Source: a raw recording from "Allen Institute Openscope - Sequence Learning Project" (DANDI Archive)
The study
Head-fixed mice on a running wheel passively watch three 2 s natural movie clips (A, B, C: greyscale close-ups of mice and their surroundings) while two-photon microscopy images visual cortical areas. Random-order sessions come before and after training sessions, which repeat A-B-C for 50 minutes. The authors ask whether neurons come to predict a learned sequence, and whether this is common to several areas.

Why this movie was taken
It is one recording of many, not selected for its content, from the start of a training session (repeats 1-11 of 500; no earlier training on record). Awake female mouse 703102, 134 days old, Cux2-CreERT2;Camk2a-tTA;Ai93: GCaMP6f in upper-layer excitatory neurons brightens when a cell fires. Anteromedial visual cortex (AM), one plane 269 µm deep. Left: fluorescence. Right: dF/F against each pixel's clip median, 0% black to +98% white; flickering speckle is noise. 142 frames, about 0.42 s apart, 0-59.31 s; 1.2 µm pixels. Clips run back to back: C at 0.8 s, A 2.8, B 4.8, then C-A-B onward every 2 s. Running speed rises from about 21 to 32 cm/s. Four raw frames are averaged per frame, motion-corrected and smoothed, limiting fine timing; activity sustained through most of the clip is hidden in dF/F.

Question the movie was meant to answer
Which cells change in brightness, when, and is there any consistent relation to the clips?

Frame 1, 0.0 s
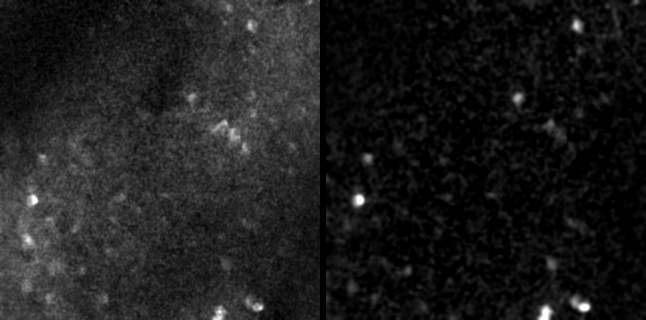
Excitatory neurons of the upper cortical layers in AM, a higher visual area, are being filmed in an awake, running mouse. They receive input from primary visual cortex and other cortical and thalamic sources, and local inhibition helps keep their firing sparse. When a cell spikes, calcium enters through voltage-gated channels and GCaMP6f binds it and brightens. It rises within a few hundred milliseconds or less and decays more slowly, so each flash is a smeared record of recent firing. The repeated clips probe whether particular cells fire reliably to one image sequence, and whether that changes as the order becomes familiar. Running, which in other work alters visual cortical gain, could also drive activity.

By the clip schedule, this moment falls late in a B presentation. Activity is already sparse but strong: about half a dozen soma-sized spots stand above their own medians, the strongest being one isolated cell and a tight group at the field's edge, while most of the tissue stays near baseline. An irregular chain of bright spots in the fluorescence is only weakly raised in dF/F, so it is probably persistently bright. The broad dim corner may lie under a surface vessel. One frame cannot tie any cell to B, since these transients could have begun earlier or be spontaneous.

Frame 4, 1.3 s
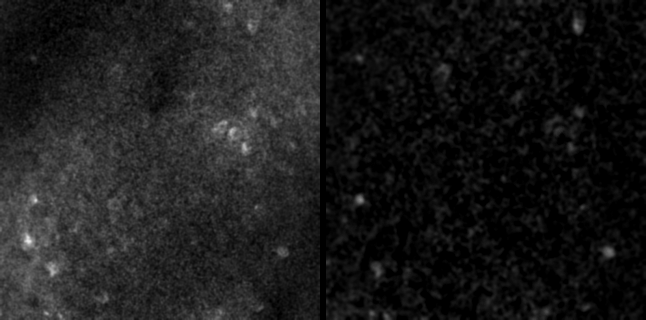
The active set turns over around the B-to-C switch: cells firing late in B fall quiet while a few others take their place. The tight group at the field's edge fades stepwise to near baseline, and the isolated strong cell declines more slowly, still about 40% above its median at 1.3 s. This fits calcium being cleared and unbinding from GCaMP6f, perhaps with some further spikes in the isolated cell.

One member of the central chain flares at 0.4 s, still in B, followed at 0.8 s by weaker rises in its neighbours and a cell just beyond; all are faint by 1.3 s. The chain's members are cell bodies, some ring-like with dark nuclei, so they are bright at baseline and also show transients.

Two modest new signals at 1.3 s, about half a second into C, could be responses to C. One presentation cannot separate that from spontaneous or running-related firing, or from slight axial movement of cells through the plane. No population-wide burst marks the switch.

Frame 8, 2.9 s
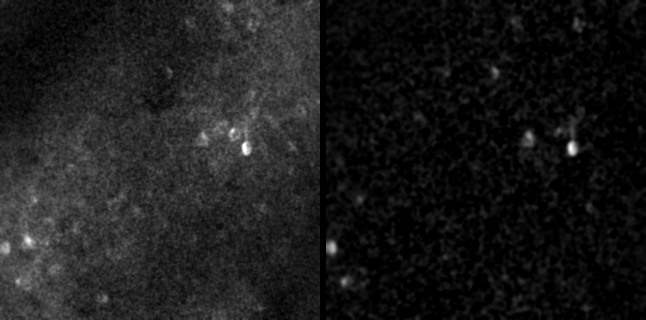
Two neurons now fire strongly during C, then a partly different set takes over around the C-to-A switch. The cell at the end of the central chain brightens sharply by 1.7 s and peaks at 2.1 s. The isolated cell on the opposite side of the field, already strong in B, fires again alongside it before its earlier calcium had cleared, then decays to faint by 2.9 s. It spans two clips, so it is not a C-selective cell.

The chain cell instead dips at 2.5 s and recovers at 2.9 s, probably through a second burst. A thin process joins its soma then, perhaps a dendrite sharing the calcium rise. A small axial shift could contribute to both.

A cell at the field's edge switches on late in C, by 2.5 s. Others brighten by 2.9 s, including one beside the chain. That is only about 0.1 s into A, and each frame pools about 0.4 s, so late-C drive, a very early A response and spontaneous firing all remain possible. Repeats must decide.

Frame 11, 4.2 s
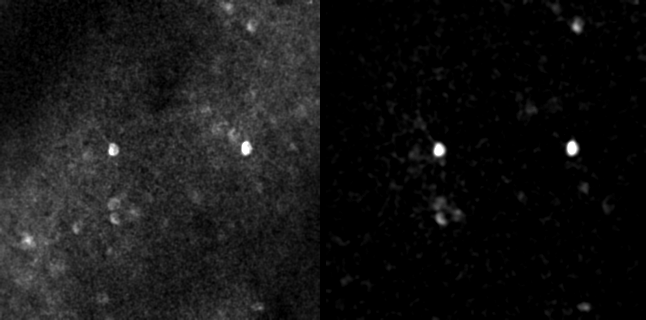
Different neurons carry successive parts of clip A, with one strong cell spanning the C-to-A switch. The end-of-chain cell, already active in C, brightens further by 3.4 s and stays at the display ceiling through 4.2 s, so it is probably still bursting and is not simply a C cell. At 3.4 s several thin processes radiate from its soma, which favours dendritic calcium over my axial-shift alternative. They fade while the soma stays bright, perhaps because thin dendrites clear calcium faster.

The late-C cells at the field's edge decay by 3.8 s. A cell on another side of the field flares at 3.4 s, about 0.6 s into A, and then dims; one near the chain peaks at 3.8 s.

By 4.2 s a previously quiet cell reaches the ceiling within one frame, with weaker, partly ring-shaped neighbours rising nearby. Shared input to a later part of A could recruit them together, but spontaneous firing remains possible until A repeats.

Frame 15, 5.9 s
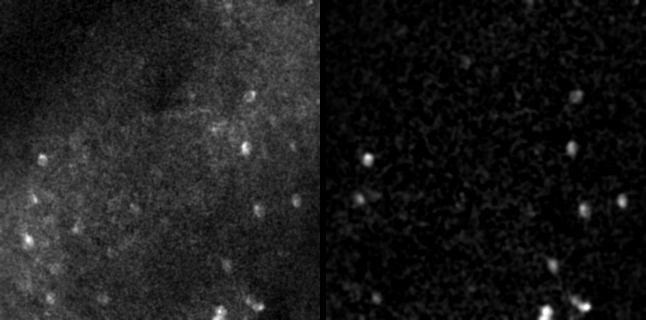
The active set turns over across the A-to-B switch. The two neurons at the display ceiling late in A dim together by 4.6 s. The brief burster is gone by 5.5 s, as expected once spiking stops, while the end-of-chain cell stays weakly raised and brightens slightly at 5.9 s, perhaps through a few more spikes. In the small cluster near the burster, one cell outlasts its neighbours to 4.6 s, so any shared drive did not keep them in step.

Different neurons then fire in a staggered order. One starts before B and peaks at 5.0 s; two on opposite sides of the field appear by 5.0 s and strengthen by 5.5 s. An edge group surges at 5.5 s and an adjacent pair joins at 5.9 s, about 1.1 s into B.

The first frame fell at almost this phase of B and also showed a bright edge group. If these are the same cells, that is a first hint of a B-locked response, but two presentations cannot exclude coincidence.

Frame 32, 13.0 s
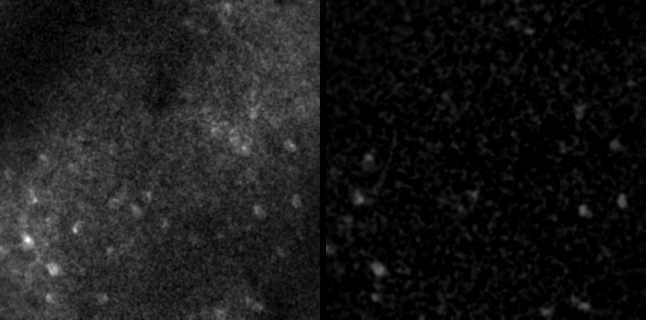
The strongest evidence yet for B-locked firing comes from a group of neurons that re-forms one clip cycle later. At 11.8 s, 1.0 s into B, the edge group, two cells on the opposite side of the field and another separated pair all brighten at their 5.9 s positions. Not all match: the chain cell and two others active then stay quiet, while one newly active cell joins, so responses vary or some firing is spontaneous. With a fixed order, B itself cannot be separated from its place in the sequence.

One member also fires strongly late in C (8.4 s), so it is not B-exclusive. Between the B presentations, different cells carry C and A, including an edge cell still bright from C into early A and, at 10.5 s, a late-A burster with faint, probably dendritic, processes.

By 13.0 s, 0.2 s into C, the B group has dimmed as its calcium clears. A cell that was bright early in the previous C is rising again, a tentative hint of C locking.

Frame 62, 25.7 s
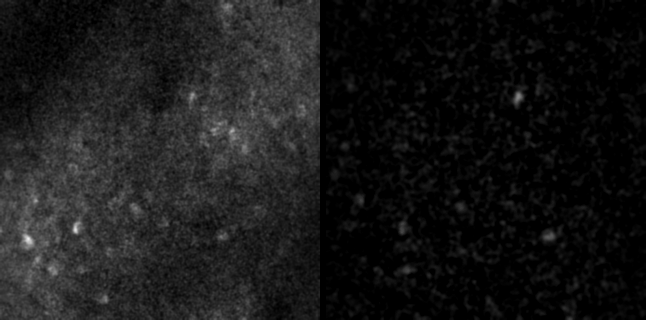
Different neurons now recur at different points of the sequence. One central-chain neuron fires strongly after both A onsets, nearing saturation at 15.6 and 21.9 s; the first burst lasts about 2.5 s. Other chain members are less regular. At 20.6 s, late in C, one saturates with thin, probably dendritic, processes; by 21.9 s it has dimmed while neighbours on either side saturate. Shared input or local excitation could link them. One of these flares again in B at 24.0 s, so it is not tied only to the C-to-A switch.

The edge group fires again in B, at about 18.1 and 23.6 s, and fades by 24.8 s as C begins. Having also fired at 5.9 and 11.8 s, it strengthens B or sequence-position locking. A lower-corner cell rises earlier, at the A-to-B switch itself (16.8 and 22.7 s, as near 4.6 and 10.5 s), probably driven by the end of A.

C holds one repeating cell: the one rising at 13.0 s peaks at 13.5 s and fires weakly at 19.3 s, but is nearly silent after 24.8 s. Otherwise C looks less reliable: of the cells bright at 19.8 s, only one is weakly raised at the matching phase at 25.7 s.

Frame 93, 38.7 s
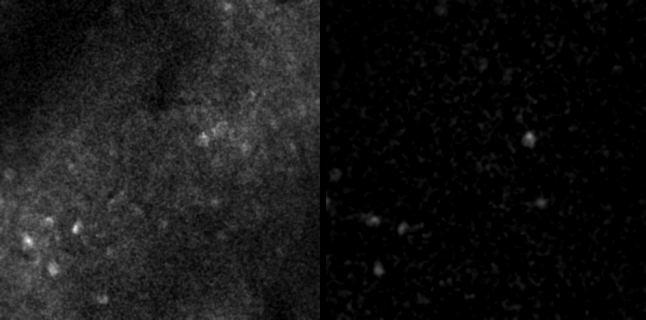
The same central-chain neuron fires after A onset in both cycles (26.9-27.8 s and 33.7-34.5 s), while its partners change. Five or six neurons in and around the chain fire together at 32.8 s, as A begins, but that neuron is not yet among them. By 33.2 s the end-of-chain cell, so active in the first cycle, is near saturation; by 33.7 s it is fading while the A-responding neuron climbs and stays bright late into A. One member of the 32.8 s set is bright again now, 1.9 s into C, while the rest are quiet. One reliable cell beside a variable subset could arise from shared input with differing thresholds, but order and clip content remain inseparable.

The edge group recurs in B but is weakening: members reach about 55-80% near 29.9 s and only 30-40% at 35.8 s. The lower-corner cell again leads it, rising at 28.6 and 34.5 s. The strongest cell at 35.8 s is also raised in C and A, so it is not clip-selective.

The early-C cell returns at 31.5 s and strongly at 37.4 s, so C does drive a repeating response, though other C-active cells vary. At 37.9 s a long, straight process brightens with no matching soma, probably an in-plane dendrite of a neuron whose soma lies outside the plane.

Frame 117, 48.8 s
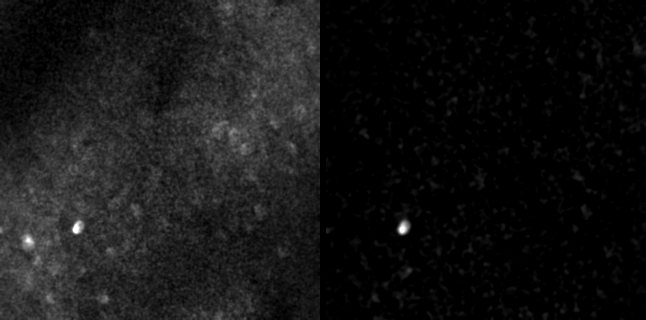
The central chain passes activity between neurons around the C-to-A switch in both cycles, in a similar order. A cell beside the chain's main A-responding neuron leads (38.7-39.1 s and 45.0-45.4 s), and that neuron peaks later, at 39.5-40.0 and 45.8 s, about 0.7-1.2 s into A; then both fade. A further cell beside the chain flares first at 44.6 s, 1.8 s into C. Staggered shared input, with each cell preferring a slightly different moment, or local excitation could produce this order.

B recruits cells away from the chain, but a changed set: the earlier edge group is almost silent at 41-43 s and only partly raised at 48.0 s. At 42.1 s a persistently bright edge cell fires strongly, with faint radiating, probably dendritic, processes. At 48.0 s, 1.2 s into B, another neuron saturates with a thin process while a small cluster rises across the field. That neuron was also weakly raised late in C at 38.7 s, so it is not B-exclusive. It alone stays bright now, just as C begins, which is carry-over from B rather than a C response.

Early C is sparse but not silent: the cell that fired early in previous C clips is raised again at 43.3-43.7 s.

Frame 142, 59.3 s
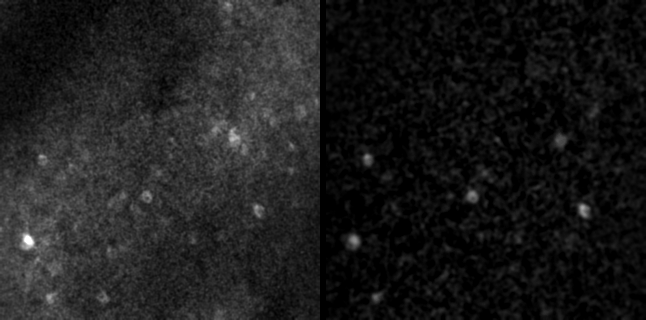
All three clips again engage recurring neurons. B recruits some of the same cells in two consecutive cycles: at 53.4 and 59.3 s, 0.6 and 0.5 s into B, a persistently bright edge cell, a cell nearby and one of an adjacent pair across the field are all raised. At 53.4 s the edge cell's radiating dendrites also light up; they fade by 54.3 s while its soma stays raised, probably after a strong burst. The match is partial: other cells differ, and the pair is weakly active in early A at 57.2 s. The neuron that saturated in the previous B is silent late in this one.

The early-C cell fires in both C clips, near 49.6 and 55.5 s, so C too has a consistent member.

The A-responding chain neuron fires at 51.3-52.2 s and again from 57.2 s, when its neighbour, rising since 56.8 s, also saturates. The neighbour dims while activity within the A-responding spot shifts by about 7-8 µm, less than a typical soma's width, probably to an overlapping adjacent cell, leaving a faint residue in B.

Across the clip, sparse ensembles combine a few reliable cells with many variable ones at consistent sequence times; within this recording fixed order prevents separating clip content from position, and neither learning nor prediction is demonstrated.

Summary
Upper-layer excitatory neurons in AM fire in small, changing groups. Spikes admit calcium, GCaMP6f brightens, and the signal outlasts the spikes as calcium clears. No field-wide burst appeared, and the active set largely turned over within each 6 s cycle.

A few cells recur at fixed points. One central-chain neuron fires after A onset: weakly near 3.4 and 9.7 s, then strongly from about 15, 21, 27, 33.7, 39, 45, 51 and 57 s, for about 1-2.5 s each. A small cell fires in the first 1.3 s of nine of ten C clips. A lower-corner cell rises around the A-to-B switch in nine of ten cycles. An edge group fires in each of the first seven B clips but weakens, and is mostly faint later. B recruits most widely: about seven sites exceed 30% dF/F 0.5-1.5 s in, against two to four at other times. Some bursts also lit thin processes, probably dendrites (3.4, 53.4 s).

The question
Yes, for a minority of cells. The chain neuron rises within about 0.9 s of all ten A onsets, eight of them strongly, with little activity otherwise; the early-C, A-to-B and B cells also keep their timing better than when cycles are shuffled. Many other cells vary from cycle to cycle.

Within this recording, clip content and sequence position cannot be separated. A later recording of the same mouse, at rest, with clips in random order (rec_16015736), helps. A cell at the matching place, probably the same neuron, responds to all nine A clips, whether grey, A, B or C came before, and stays near baseline in B, C and grey. Its response therefore probably reflects A's content and needs neither the fixed order nor running. Learning and prediction are not demonstrated.

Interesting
1. The chain neuron responds weakly to the first two A clips and strongly from the third, while the B edge group weakens. Rapid plasticity, adaptation and arousal could contribute; running rises only gradually, and on average correlates negatively with activity in anterior areas including AM [PMC8967903]. The fine tissue pattern also changes slowly over the first 15-20 s without sideways drift, so a small axial shift is a serious alternative for the chain's early change. Test it across animals with axial position tracked.

2. Within some bursts (about 33.7-35 and 57-59 s) activity at the chain site moves by about 5-8 µm, probably from one soma to an overlapping neighbour. This could reflect different tuning to successive images or local excitation. I am moderately sure of the shift, unsure of the cause. Test with faster imaging, cell segmentation and single-cell optogenetic stimulation.

3. A cell beside the chain often brightens at the C-to-A switch (for example 2.9, 38.7 and 45.0 s), which could look like anticipation of A. In the random-order recording, a cell at its matching place rises about 1.8-2.2 s after C onset in six of eight C clips, whether A, B, C or grey follows. Late-C content or C's ending therefore explains the timing better than anticipation, if it is the same cell. Test by shortening C or freezing its last images.

